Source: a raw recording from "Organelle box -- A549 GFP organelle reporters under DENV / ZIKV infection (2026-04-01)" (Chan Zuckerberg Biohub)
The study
Live human A549 lung adenocarcinoma cells, each well carrying one GFP-tagged organelle marker (SEC61B, TOMM20, EEA1 or CLTA), were imaged in 3D every 6 h on a spinning-disk confocal, either uninfected or after Dengue or Zika virus was added.

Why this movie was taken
It is one field of a systematic collection, not chosen for what it shows. With the EEA1 marker there are 17 Zika, 17 Dengue and 16 uninfected fields, two wells per condition; this one is Zika, well C5. Left panel: GFP-EEA1, a marker for early endosomes, as a maximum projection that may not span the whole cell depth (gamma 0.7, fixed contrast, brightest parts can saturate). Right panel: the same field in label-free phase, one plane, reconstructed from brightfield. Scale 0.352 µm per pixel. There are only 4 frames, at 0, 6, 12 and 18 h after the first frame; filming began a few hours after virus was added, exact delay and dose not given. No channel reports which cells are infected. Cells can move, divide or detach unseen between frames. Bleaching, drift and focus are uncorrected. Fields of one well may overlap and are not independent replicates.

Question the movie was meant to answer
Do the EEA1 signal and the number, shape and appearance of the cells change over 18 h in a Zika-exposed well, and does any change differ from uninfected wells?

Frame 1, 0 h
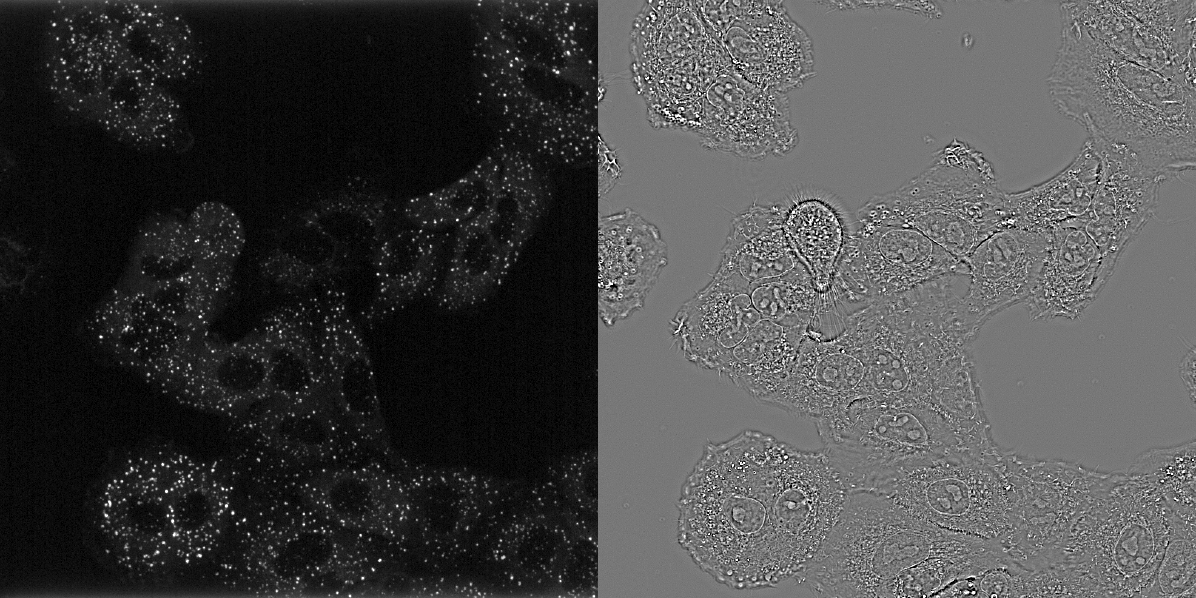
These A549 lung epithelial cells sort what they take up through early endosomes, which GFP-EEA1 marks here. EEA1 cycles between the cytosol and endosome membranes, where it binds Rab5 and the lipid PI3P and tethers vesicles so that they fuse. Cargo is then recycled to the surface or sent on toward lysosomes. In other work, Zika enters by clathrin-mediated endocytosis, fuses from acidified endosomes and then replicates on remodelled ER. Because filming began hours after virus was added, much of the first entry wave has probably passed, so the movie mainly probes whether the endosome system and cell health hold up afterwards.

The endosome system now looks ordinary: separate puncta fill the cytoplasm around dark nuclei, over a faint haze that is probably cytosolic EEA1, with no single large perinuclear cluster. Cells differ in signal. One spread cell with two nuclei carries bright, dense puncta, while a neighbour in the central island is dim, probably because tagged-protein levels vary. Most cells are flat, with clear nuclei and nucleoli, in islands separated by open substrate. One teardrop-shaped cell has rounded up on retraction fibres yet keeps its puncta; it may be entering mitosis or detaching. None of this identifies an infected cell.

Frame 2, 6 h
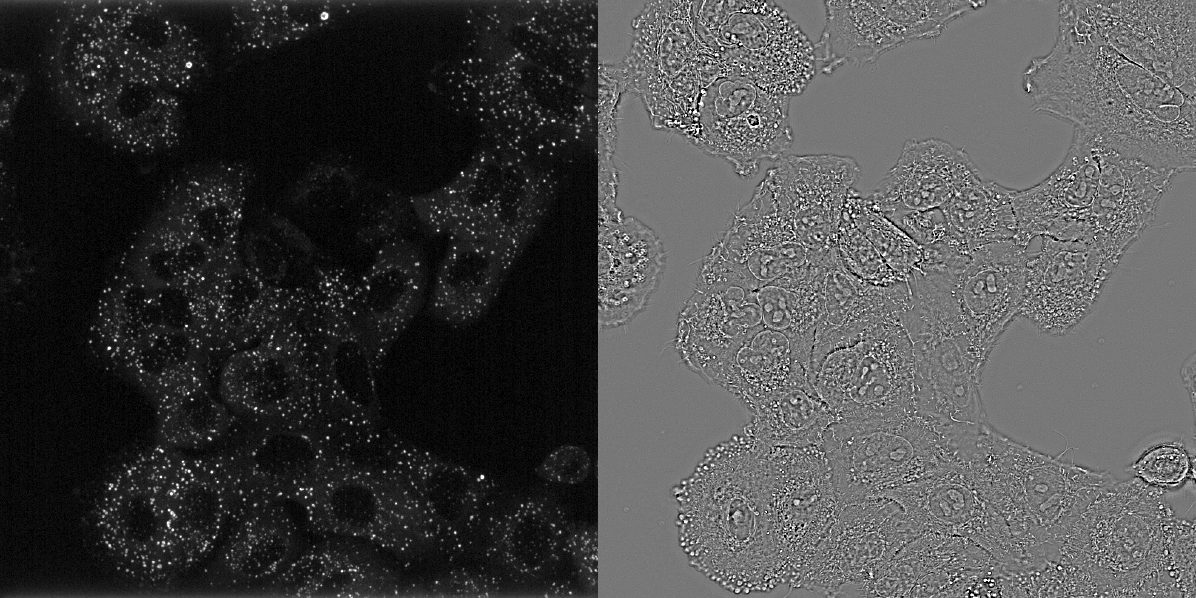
The early endosome system keeps its dispersed organisation while the cells rearrange around it: EEA1 puncta still fill the cytoplasm as separate spots, at about the same density per cell area, with no clumping or shift into the cytosolic haze. Two enlarged EEA1-rimmed rings, each about 2–3 µm across, stand out: one at the outer edge of the upper-left cluster, the larger in a separate cell across the gap. Homotypic fusion or macropinocytosis could make such bodies, but two are not evidence of a viral effect.

The teardrop cell is no longer rounded. Flat, puncta-bearing cells occupy its place, so it probably respread, perhaps after dividing, though detachment is possible. Next to them, two compact cells with dim marker abut along a straight interface, as newly divided sisters would. The dim patch now appears to hold about four nuclei instead of two, so division probably helped crowd the central island, along with migration. A small rounded cell with mostly hazy EEA1 signal sits at the edge of the lower sheet; its fate is open.

The bright binucleate cell persists, its margin now more strongly beaded, possibly from blebbing or retraction. Most cells remain attached with clear nuclei, so there is no widespread cytopathic effect yet.

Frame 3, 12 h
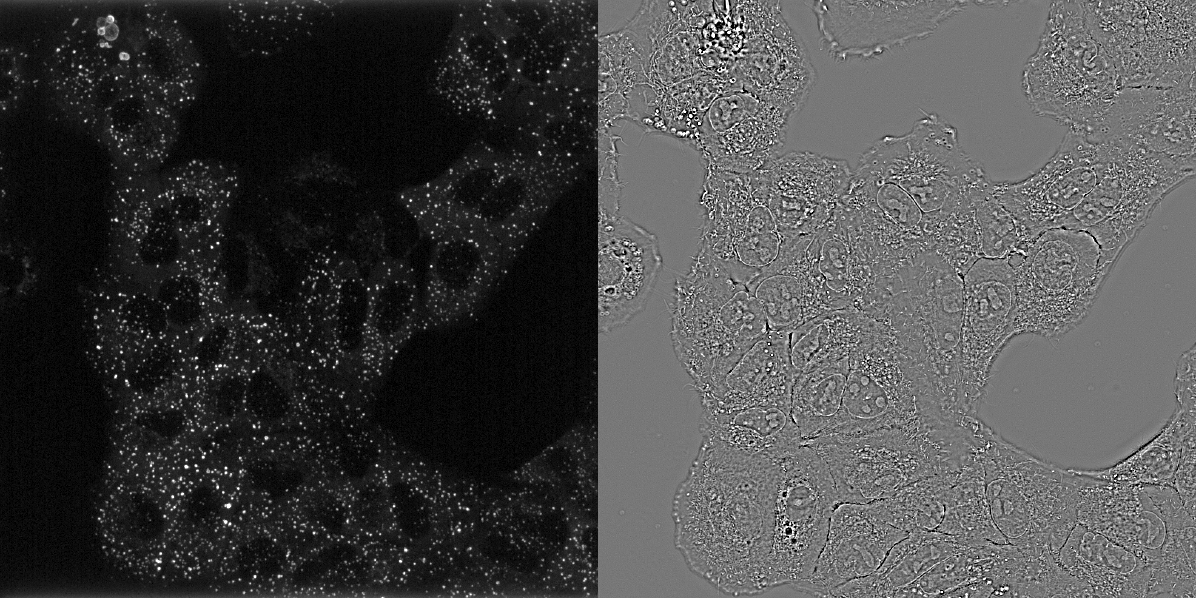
Early endosomes remain dispersed in most cells, but the upper-left cluster now holds a knot of swollen, EEA1-lined compartments, the largest about 5 µm across, several times wider than ordinary puncta. They lie along one side of a coarse, strongly refractile mass about 15 µm wide. The largest EEA1 ring matches a vacuole there, but most of the mass carries no EEA1 rim. The mass may therefore be a blebbing or dying cell, or its fragments, lying on the cluster. EEA1 on the rims suggests endosomes or macropinosomes that fused or failed to shrink, or early phagosomes around engulfed debris; epithelial cells can engulf apoptotic neighbours (PMC5712531). The 6 h ring in this cluster lay some 30 µm away, so it is not an evident precursor. Zika causes vacuoles in some cell types, in other work with ER dilation, but one site cannot show a viral cause.

Elsewhere the sheet looks healthy. The small rounded cell at the lower sheet's edge has given way to spread cells, probably by respreading. In the central island, two nuclei sit side by side where one large cell lay, consistent with division or migration. The beaded margin has smoothed, so that change was reversible. A border now visible beside its second nucleus suggests the "binucleate" cell may be two neighbours; the one on that side contains dark, droplet-like bodies, small at 6 h and now larger.

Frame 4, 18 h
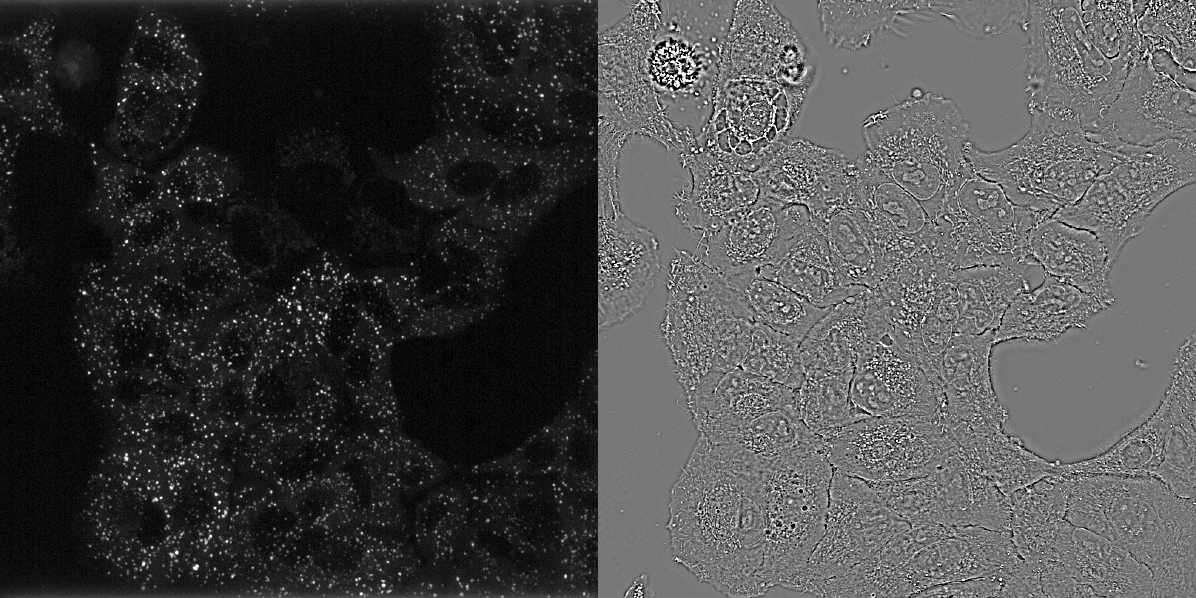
The early endosome system holds up in most cells while damage concentrates in the upper-left cluster, which has lost a cell. The large cell beside the swollen EEA1 compartments is gone, with its nucleus and all its puncta, and bare substrate strewn with small particles takes its place. In that gap sits a compact, coarsely granular round body about 18 µm wide with only blurred EEA1 haze, probably that cell dying or dead and lifted out of focus, though six hours went unseen. The EEA1-lined knot has vanished too. A smaller granular body lies at the edge of a surviving neighbour. Below that neighbour, another cell has large, clear bulges ringing its cell body in phase. Its EEA1 stays punctate, with about as many puncta as before, and does not outline the bulges, so they are not simply enlarged early endosomes; swollen ER, later endocytic vacuoles or surface blebs are possible. Zika-induced vacuolation would fit, but so would ordinary stress or death.

Elsewhere, cells stay spread with clear nuclei, and EEA1 remains in separate puncta, though these are about 14% fewer per cell area than at 12 h, back near the starting density. Bright- and dim-marker neighbours have shifted within the sheet, so local brightness partly reflects cell movement. The droplet-bearing cell persists. This interval shows focal injury without general endosome collapse.

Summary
A549 cells sort internalised cargo through early endosomes, where EEA1 joins Rab5- and PI3P-bearing membranes and tethers them for fusion. In other work, Zika enters through this route (PMC7069030) and then replicates on ER, so filming hours after exposure mostly tests later endosome organisation and cell health.

At 0 h, dispersed EEA1 puncta filled the cytoplasm of cells in separate islands, with marker level differing between neighbours. By 6 h the rounded teardrop cell had given way to spread cells, a compact dim pair suggested a recent division, and two EEA1 rings of 2–3 µm had appeared in different cells. By 12 h the upper-left cluster had joined the central island and held a knot of EEA1-lined compartments up to about 5 µm, beside a coarse refractile mass. At 18 h the large cell at that site was gone, leaving bare substrate and a granular, probably dying body, and a neighbour carried large clear bulges. Most other cells stayed spread, more crowded, and punctate.

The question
This movie answers the question for its own field; the comparison with controls is only suggestive. EEA1 keeps its punctate, dispersed pattern. Puncta per 1000 µm² of cell area went 41, 43, 46 and 40, so there is no collapse and no net gain. In three uninfected fields the density rose (41 to 52, 46 to 53, 48 to 64), but it also rose in two other Zika fields, one from this same well (48 to 54) and one from the other (57 to 69). This field's lack of rise is therefore not a consistent Zika effect, and cell loss, marker level, movement, bleaching or focus could contribute. Cells covered about 68% of the field at 0 h and 85% at 18 h, through division, migration or both; uninfected fields filled in similarly. Single EEA1 rings and rounded or granular cells also occur without virus. The 5 µm knot and the bulging cell had no match in the five other fields viewed, but each is one event. In other work, Zika-infected A549 monolayers began to decline near 24 h at a multiplicity of 1 (PMC9431523), so little general damage by 18 h of filming would not exclude infection. Infected cells are unmarked, so nothing can be attributed to Zika.

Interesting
1. EEA1-lined vacuoles beside a refractile mass (12 h) preceded loss of the cell at that site (18 h). Stalled endosome maturation, for instance through impaired PIKfyve, or macropinocytosis could precede death; alternatively the mass was already dying material and the rings were early phagosomes around fragments. The swelling and the cell loss are clear; their link is uncertain. Test: image every 5–10 minutes with dextran, LAMP1 and a death dye, and score vacuoles blind in uninfected wells.

2. The bulging cell at 18 h keeps ordinary puncta while EEA1 does not outline its bulges, suggesting a different process from the 12 h vacuoles: ER swelling, late endosomes or blebbing. Zika-infected myoblasts vacuolate in a paraptosis-like way (PMC7508361). Confidence is moderate that they differ, low on identity. Test: SEC61B, LAMP1 and membrane labels in 3D, then viral antigen staining of the same cell.

3. The cell beside the bright spread cell carries dark bodies, small at 6 h, largest at 12 h and more scattered at 18 h. They could be lipid droplets, which dengue capsid uses in other work (PMC2760139), or lysosomal material; focus may alter their apparent size. Their persistence is clear, but identity is a guess. Test: BODIPY and LysoTracker, with viral RNA detection and uninfected controls.

